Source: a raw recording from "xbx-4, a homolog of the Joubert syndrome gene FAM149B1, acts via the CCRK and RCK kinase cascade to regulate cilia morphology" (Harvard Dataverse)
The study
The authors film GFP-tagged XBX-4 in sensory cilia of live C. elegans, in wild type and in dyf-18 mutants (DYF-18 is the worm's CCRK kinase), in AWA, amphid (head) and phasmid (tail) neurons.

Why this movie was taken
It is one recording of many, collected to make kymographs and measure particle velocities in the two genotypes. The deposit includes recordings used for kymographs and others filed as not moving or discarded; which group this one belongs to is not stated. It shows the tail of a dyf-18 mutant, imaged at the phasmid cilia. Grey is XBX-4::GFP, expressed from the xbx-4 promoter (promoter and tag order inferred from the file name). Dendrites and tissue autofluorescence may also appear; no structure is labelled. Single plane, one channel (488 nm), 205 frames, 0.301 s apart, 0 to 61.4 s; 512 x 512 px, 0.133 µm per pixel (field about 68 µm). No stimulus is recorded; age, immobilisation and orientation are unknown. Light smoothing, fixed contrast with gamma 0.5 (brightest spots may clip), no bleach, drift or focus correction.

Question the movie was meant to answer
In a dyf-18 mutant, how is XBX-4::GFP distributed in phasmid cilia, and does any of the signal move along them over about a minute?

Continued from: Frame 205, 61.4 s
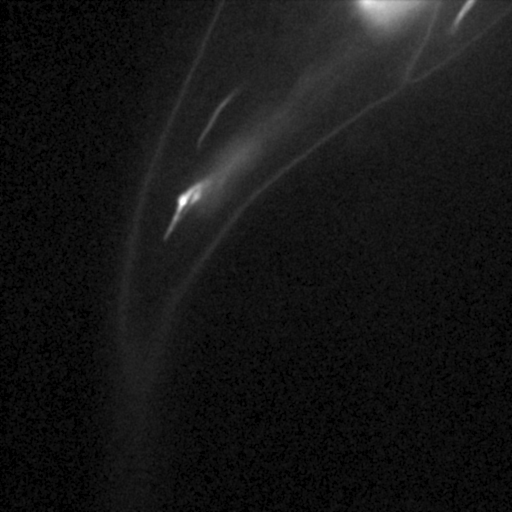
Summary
Phasmid neurons make XBX-4 in their cell bodies and must deliver it along dendrites to cilia near the tail tip. There, IFT motors can carry proteins in and out, partly under the control of kinases such as DYF-18. In this mutant, XBX-4::GFP still reaches the cilia. From 0 to 61.4 s, one cilium keeps its brightest pool at the probable base and a weaker, continuous signal along a shaft about 6 µm long.

Within this stable pattern, faint patches of XBX-4::GFP move slowly outward, at about 0.2 to 0.4 µm/s. The clearest run along the first shaft at 5.4–11, 24.7–31 and 53.6–60 s. They stand only 5–12% above the shaft and cannot be seen in single steps. No inward movement of similar contrast appears.

At 37.0–37.6 s a sudden small tail or focus shift brightens base, neighbouring patch and an unconnected streak together. The patch then looks like a second base, with an extension converging on the first shaft. These are probably PHA and PHB cilia sharing a channel. Loads also move outward along this extension at 38–42 and 49–52 s.

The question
Distribution is fairly clear: without DYF-18, XBX-4::GFP enters at least one phasmid cilium, and probably two, concentrates at the probable base and continues at lower level along the shaft (0.0, 40.9, 61.4 s). Wild-type recordings from the same set also show the base brightest, so base enrichment is not peculiar to the mutant.

Some of the signal moves. The outward features recur before and after the focus shift at a common speed near 0.3 µm/s, whereas the body outline and separate streak show no such movement. I am fairly confident of slow outward movement, less so of each individual feature, and beyond the junction a feature could belong to either cilium. Faster or inward trains of about 10% contrast, if similarly frequent, should have been noticed; dimmer ones could be missed.

In two wild-type recordings, XBX-4::GFP moves outward at about 0.6 to 1 µm/s, and one of them also shows clear return at about 1 µm/s. Slower traffic in the mutant would fit a role for DYF-18 in IFT: it is needed to activate the kinase DYF-5 fully, and losing these kinases lengthens cilia partly by altering IFT (PMC9391949). But two other mutant recordings gave no clear speed, so a slowing caused by losing DYF-18 is suggested, not shown.

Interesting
The visible traffic is slow even beyond the transition zone. In other work kinesin-II is this slow only in roughly the first micrometre of phasmid cilia, then accelerates (PMC11043347). Perhaps kinesin-II keeps hold of the trains farther out without DYF-18, or OSM-3 is less active. Tracking both motors together with XBX-4 would tell.

The two endings carry unequal signal (40.9 s), perhaps because PHA and PHB express or admit different amounts of XBX-4, or because one lies out of focus. I am fairly confident of two endings, but not of different levels. Cell-specific markers and z-stacks would test this.

The base loses about 15% of its signal in the first 36 s, while the probable cell body and the separate streak lose about 10%, so bleaching explains most of it. The pool could be tethered or refilled from the dendrite, and the later focus shift and clipping limit this reading. FRAP of base and shaft, with a transition-zone marker, would separate these.

A separate curved streak, roughly 9 µm long, lies forward of the cilia and brightens with the focus shift. It is probably cuticle or autofluorescence; another cilium is possible but less likely. Imaging non-transgenic siblings and adding an axonemal marker would tell.

